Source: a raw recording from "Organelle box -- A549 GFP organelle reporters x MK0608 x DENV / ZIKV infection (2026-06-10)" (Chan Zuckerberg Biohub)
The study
Live A549 human lung adenocarcinoma cells carrying one GFP organelle marker and one mCherry virus reporter are imaged with or without virus, in the antiviral MK-0608 (blocks viral genome replication) or its solvent DMSO. With this marker there are four conditions: uninfected or Zika virus, each with DMSO or 30 uM MK-0608.

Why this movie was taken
It is one field of well 02, uninfected with DMSO, the no-virus, no-drug control; nobody chose it for what it shows. Top left: GFP-G3BP1 (stress granule marker), maximum projection that may not span the full cell depth. Top right: label-free phase, one plane. Bottom left: mCherry pAL17, a ZIKV translocation sensor (from general knowledge, such sensors are anchored in the endoplasmic reticulum and enter the nucleus when cut by viral protease). Bottom right: merge, GFP green, mCherry magenta. Spinning-disk confocal, 0.352 µm per pixel. Four frames, at 0, 6, 12 and 18 h after the first, so cells can move, divide or detach unseen. Fixed contrast, gamma 0.7, brightest parts may saturate; no bleaching, drift or focus correction.

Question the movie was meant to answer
Without virus or drug, how are G3BP1 and the sensor distributed in the cells, and does either, or the cell layer, change over 18 h?

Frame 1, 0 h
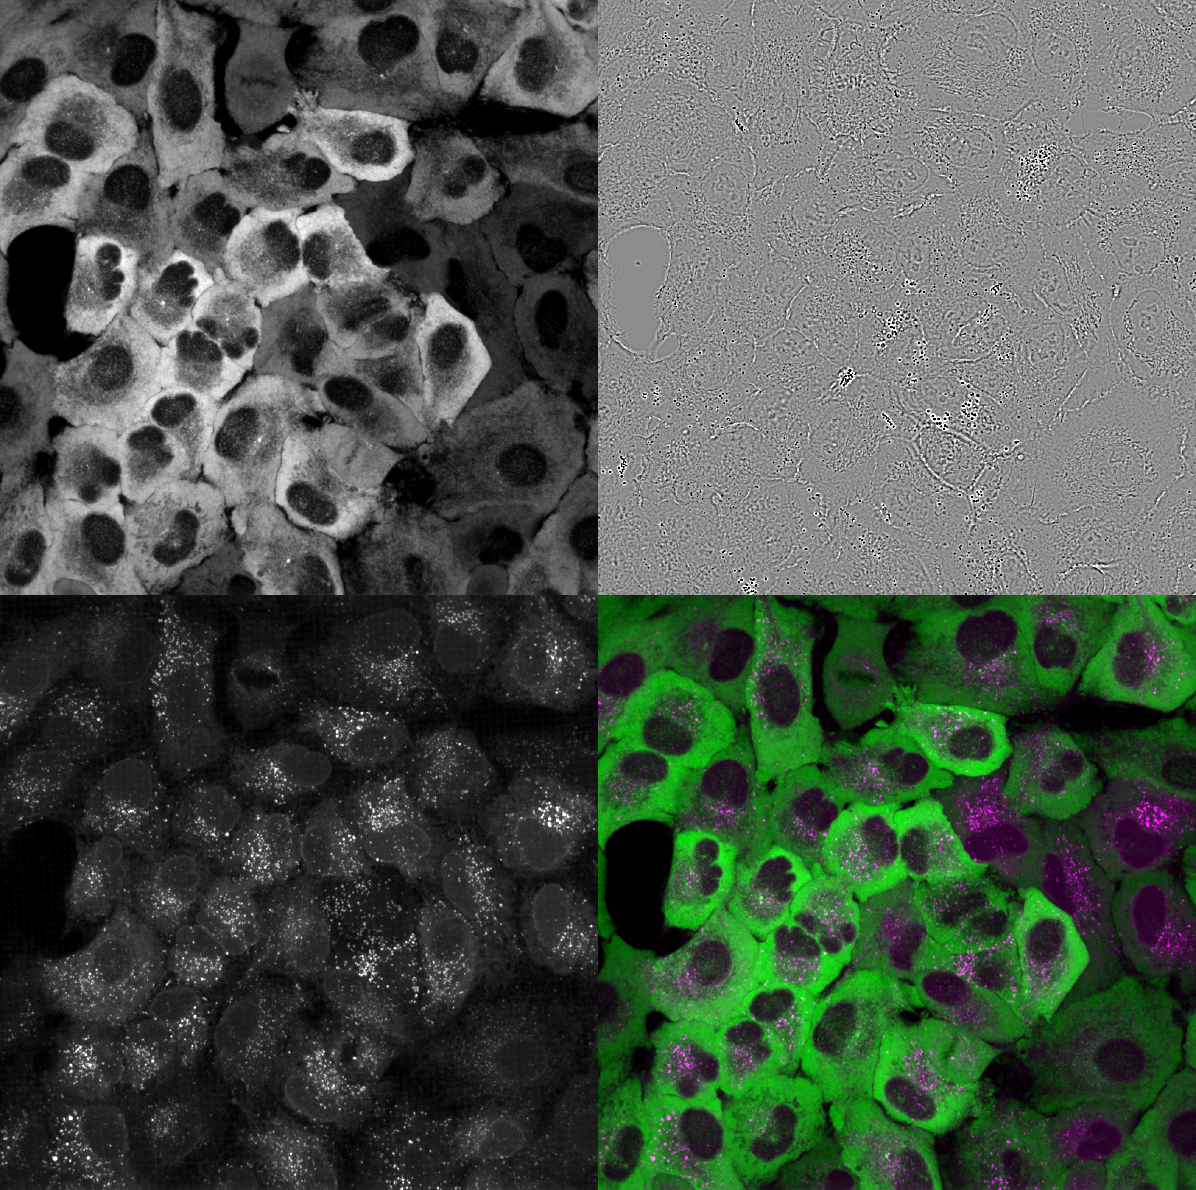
These A549 cells form a nearly confluent epithelial layer and carry two reporters of infection. G3BP1 is an RNA-binding protein that is normally dispersed in the cytoplasm; in other work, when stress stalls translation, it condenses with untranslated mRNA into stress granules. The pAL17 sensor should stay anchored in the ER until Zika protease cuts it and frees mCherry to enter the nucleus. With no virus and no drug here, this well tests what both reporters do on their own over 18 h.

The cells look unstressed. G3BP1 fills the cytoplasm smoothly and is largely excluded from nuclei, at levels that differ widely between neighbours, probably reflecting unequal reporter expression. A few cells hold one or a few small bright spots near the nucleus, too sparse to suggest a stress granule response. The sensor faintly outlines several nuclear envelopes, as expected for ER anchoring, and no nucleus is strongly filled. Its brightest signal is in perinuclear puncta, possibly lysosomes where mCherry resists degradation, though autofluorescence could contribute.

The layer is proliferating: at least two cells have a plate-like chromosome shadow typical of metaphase. The sensor leaves a dark zone around each plate, as expected if ER and vesicles are kept out of the spindle (a membrane-free zone known from other work, PMC9066052). A cluster of G3BP1-rich cells has lobed nuclei, perhaps from earlier faulty divisions. The layer is still open at a smooth-edged gap of about 900 µm² and a narrower cleft.

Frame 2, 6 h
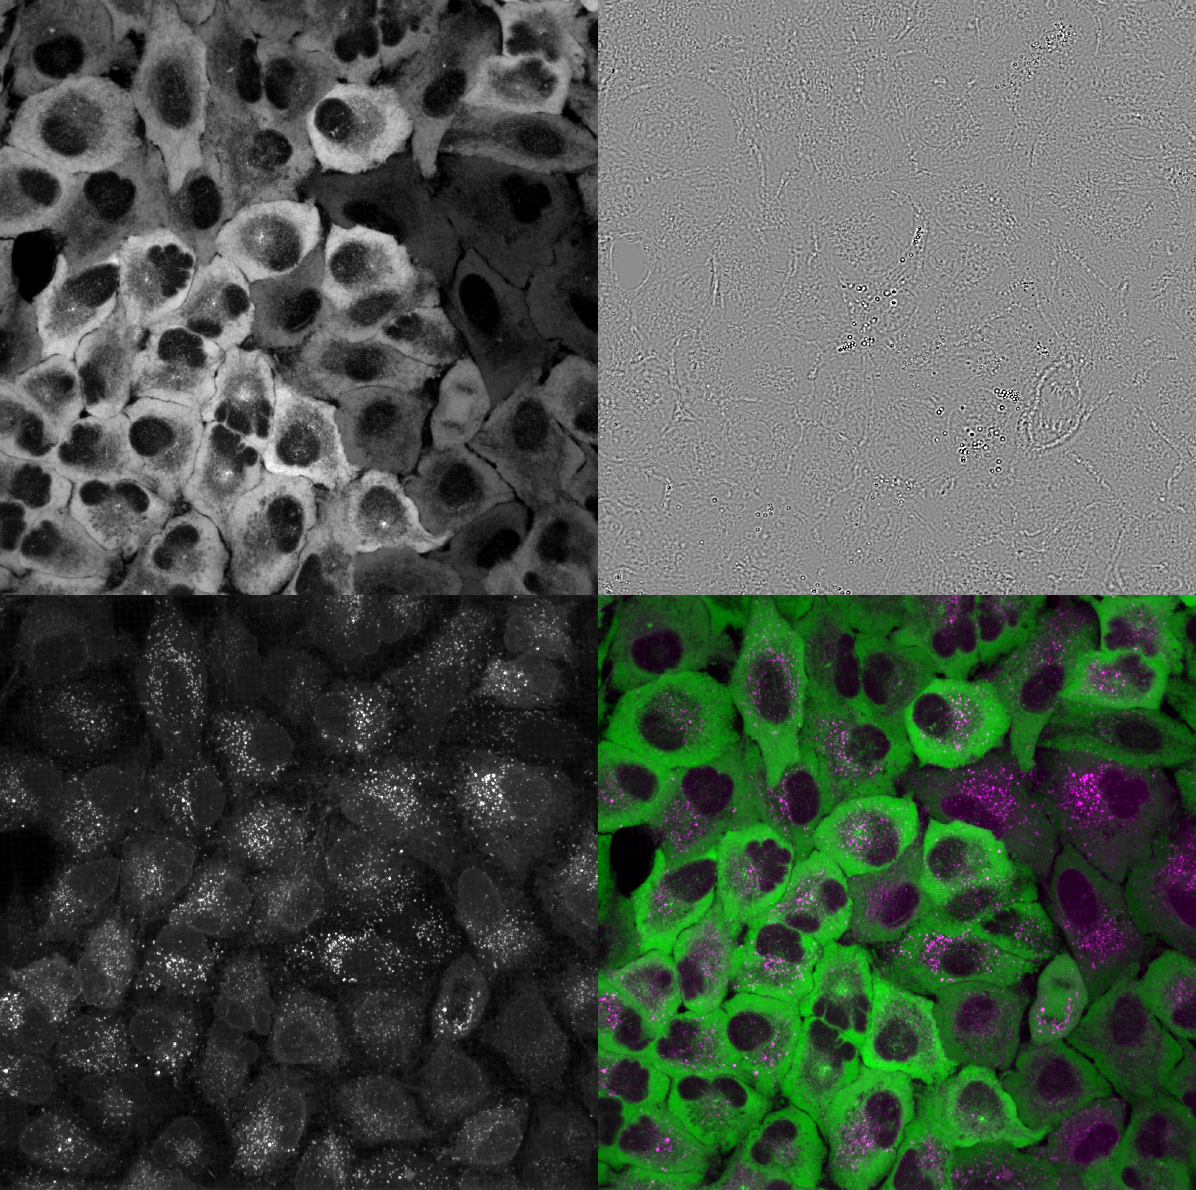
The layer keeps growing and spreading, with no sign of stress. Cells bordering the gap have spread or moved into it, leaving roughly a third of its area open, and cells now cover the narrower cleft. One cell is now in anaphase, its two separated chromosome plates showing as parallel shadows in G3BP1, and its sensor puncta stay in the cytoplasm around them.

Two adjacent G3BP1-rich cells mirror each other, with lobed nuclei along their shared border and a bright G3BP1 focus on each far side. They are probably recent daughters, whose foci may mark the centrosome region. This weakens my suggestion that lobing reflects faulty division: nuclei may be lobed while they reform after mitosis. In HeLa cells, misplaced microtubules during nuclear reassembly give lobed nuclei even though chromosomes probably separate correctly (PMC4350100), so faulty division is not required, though it could still contribute.

G3BP1 otherwise stays diffuse, with only sparse perinuclear spots, so there is still no stress granule response. The sensor remains in puncta and faint nuclear rims without filling nuclei, consistent with no detectable cleavage in the absence of viral protease.

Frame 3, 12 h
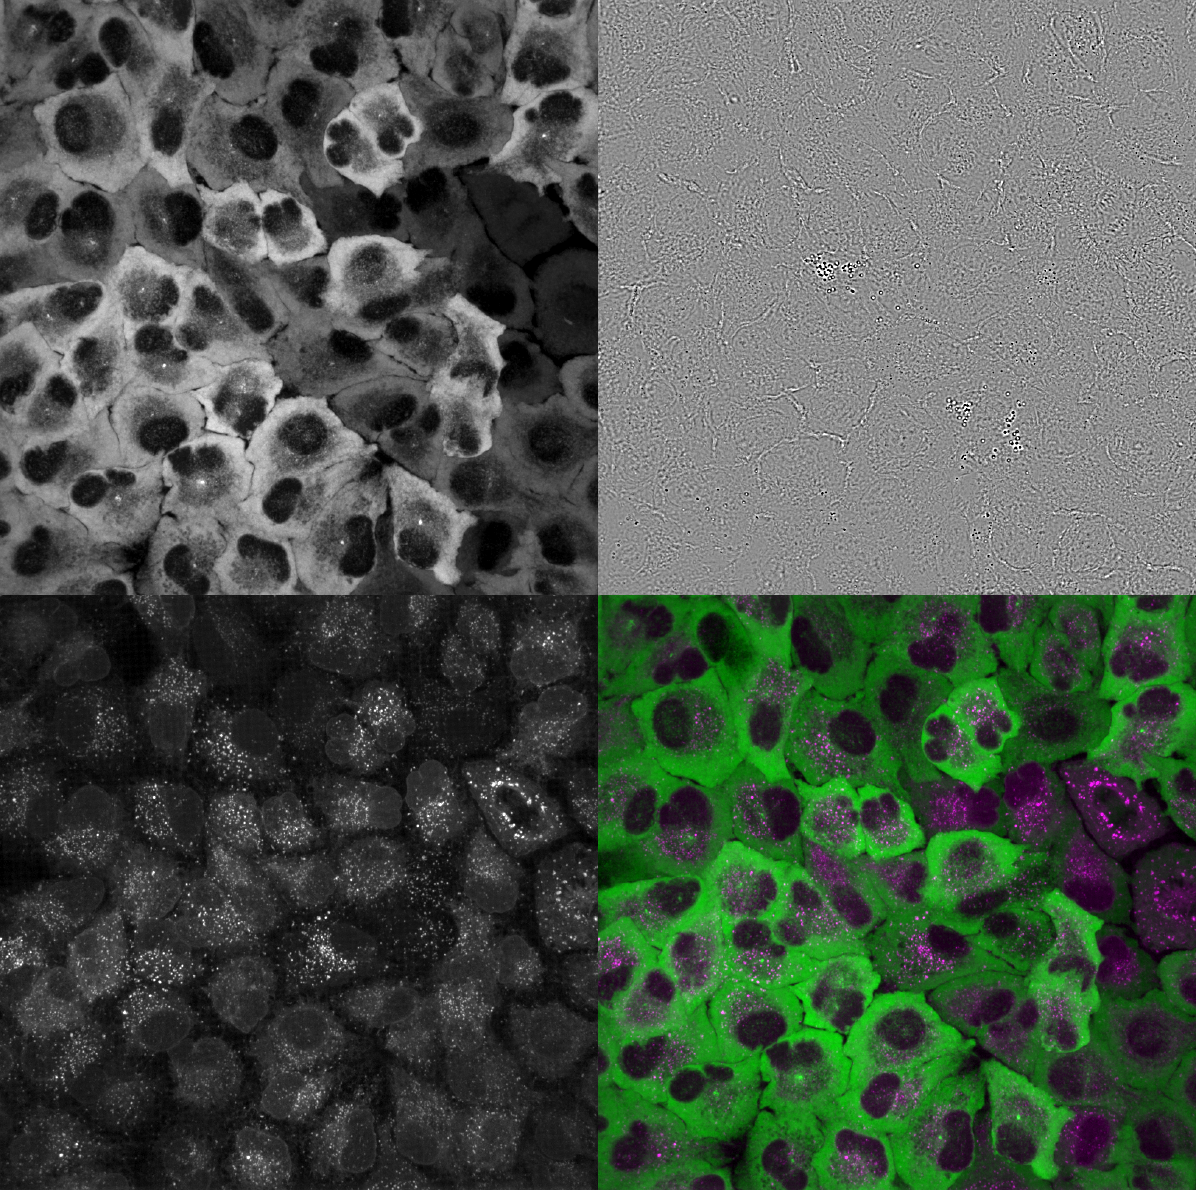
The layer closes up and keeps dividing without stress: cells now cover the gap completely, leaving only thin seams. One G3BP1-poor cell is in anaphase, with two separated chromosome plates as faint shadows in G3BP1. Its sensor puncta are bright and form a ring around the division area, as expected if the spindle keeps membranes out. A G3BP1-poor neighbour also lacks a clear nuclear shadow and its puncta are spread around the cell, so it is probably in mitosis too.

Two rounded, single-nucleus, G3BP1-rich cells seen at 6 h appear to have been replaced by pairs of similarly bright, tightly apposed cells. These are probably their daughters, though the divisions fell between frames. Their lobed or notched nuclei support lobing as a stage after mitosis, and the mirrored pair from 6 h now seems less finely lobed. Lobing also persists in other cells, so slow rounding or abnormal nuclear architecture in this cancer line may contribute.

G3BP1 stays diffuse. Several cells carry one compact focus beside the nucleus, fitting a centrosomal region better than stress granules, which would be multiple and scattered. Nuclei carry a weak sensor haze, on average no brighter than the nearby cytoplasm, possibly overlying ER or slight leak, without the strong filling that cleavage should give.

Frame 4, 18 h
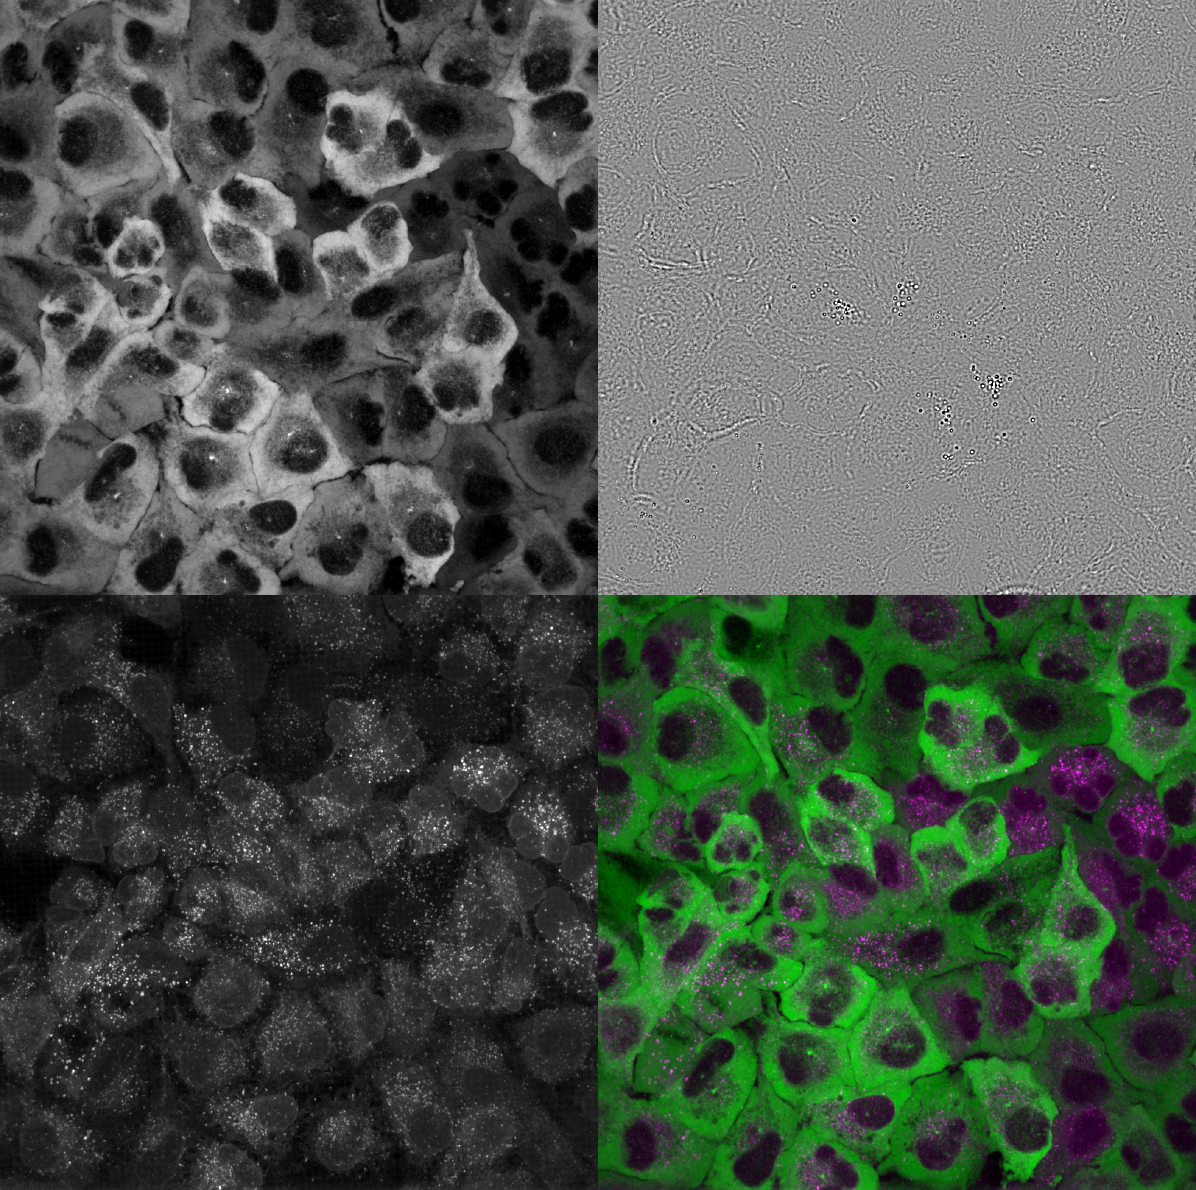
The uninfected layer is still dividing at 18 h. Two touching cells now hold thin chromosome plates in cytoplasm uniformly filled with G3BP1, either the two halves of one late anaphase or telophase, or two neighbours in mitosis. A G3BP1-rich cell with one nucleus at 12 h appears to have been replaced by a close pair. Two small, rounded cells with lobed nuclei nearby are probably also recent daughters.

Where the G3BP1-poor anaphase cell and its probably mitotic neighbour lay at 12 h, several similarly dim cells now have deeply lobed nuclei and more dispersed sensor puncta. They are probably the daughters, which is the most direct sign here that nuclei can be lobed soon after division: the mother was seen separating its chromosomes within the previous 6 h.

G3BP1 remains diffuse apart from single or paired foci beside nuclei, the pairs strengthening the centrosomal guess. The sensor still fills no nucleus strongly. Its brightest puncta are about a third dimmer than at 0 h while its diffuse signal is slightly higher, perhaps because dividing cells share out old puncta, although bleaching could contribute. Over 18 h, the reporters show no evident stress granule response or sensor cleavage.

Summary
Uninfected A549 cells form an epithelial layer that spreads and divides while carrying two reporters of infection. G3BP1, an RNA-binding protein, stays dispersed in the cytoplasm unless stress stalls translation and, as known from other work, condenses it into stress granules. The pAL17 sensor should remain ER-anchored until viral protease releases mCherry to the nucleus.

At 0 h the layer was nearly confluent, with metaphase cells, one open gap and a narrower cleft. By 6 h cells had covered the cleft and about 70% of the gap, and one cell was in anaphase. By 12 h the gap had closed, another cell was in anaphase, and close pairs had probably replaced two rounded, G3BP1-rich cells. At 18 h, chromosome plates and further probable daughters showed that division continued. Throughout, G3BP1 stayed diffuse at levels varying between cells, while the sensor kept its cytoplasmic puncta and faint nuclear rims. Mitosis briefly rearranged both: chromosomes excluded G3BP1, and the sensor stayed outside the division area, fitting the spindle's membrane-free zone (PMC9066052).

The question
The movie answers clearly for large changes and partly for subtle ones. G3BP1 is diffuse, cytoplasmic and largely excluded from nuclei in all four frames, with sparse juxtanuclear foci and no rise in bright spots. In a field of an infected, untreated well, such spots rose nearly fivefold over 18 h. The sensor fills no nucleus strongly: nuclear haze stays at about 0.9 to 1.0 times the nearby cytoplasm, against about fivefold in that infected field at 18 h. Overlying ER, slight leak or out-of-focus light could explain the haze. The brightest sensor puncta dim by about a third while diffuse sensor rises slightly, a trend shared by another field of this well. The layer changes most, closing its gap between 0 and 12 h and dividing throughout. Six-hour gaps could hide brief stress granules or cell loss, and one field cannot set the baseline for the well.

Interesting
1. Single or paired G3BP1 foci sit beside nuclei, clearest from 6 h in G3BP1-rich cells. They may be G3BP1 at centrosomes, or overexpression aggregates. I am moderately confident that they are not a typical stress response; granules in the infected field were many and scattered. Pericentrin and endogenous G3BP1 staining, with arsenite as a positive control, would test this.

2. Many nuclei are lobed. Deeply lobed nuclei at 18 h lie where a cell was in anaphase at 12 h, and a mirrored, lobed pair at 6 h seems smoother by 18 h, so lobing may often be a stage after mitosis. One probable daughter pair at 12 h stays lobed, and its dividing seam is incomplete at 18 h; overlap or failed cytokinesis could explain this. Lobing is certain, but its cause and the cells' identities are not. Imaging every few minutes with chromatin and membrane markers would tell.

3. Sensor puncta outshine the expected ER pattern even without virus, suggesting mCherry, which resists lysosomal proteases (PMC10085801), accumulates in lysosomes as the sensor turns over. In another field of this well, a cell with almost no sensor had much fainter puncta than its neighbour, so autofluorescence probably explains only part. I am moderately confident. LysoTracker colocalization, lysosomal inhibition and sensor-free cells would separate these.

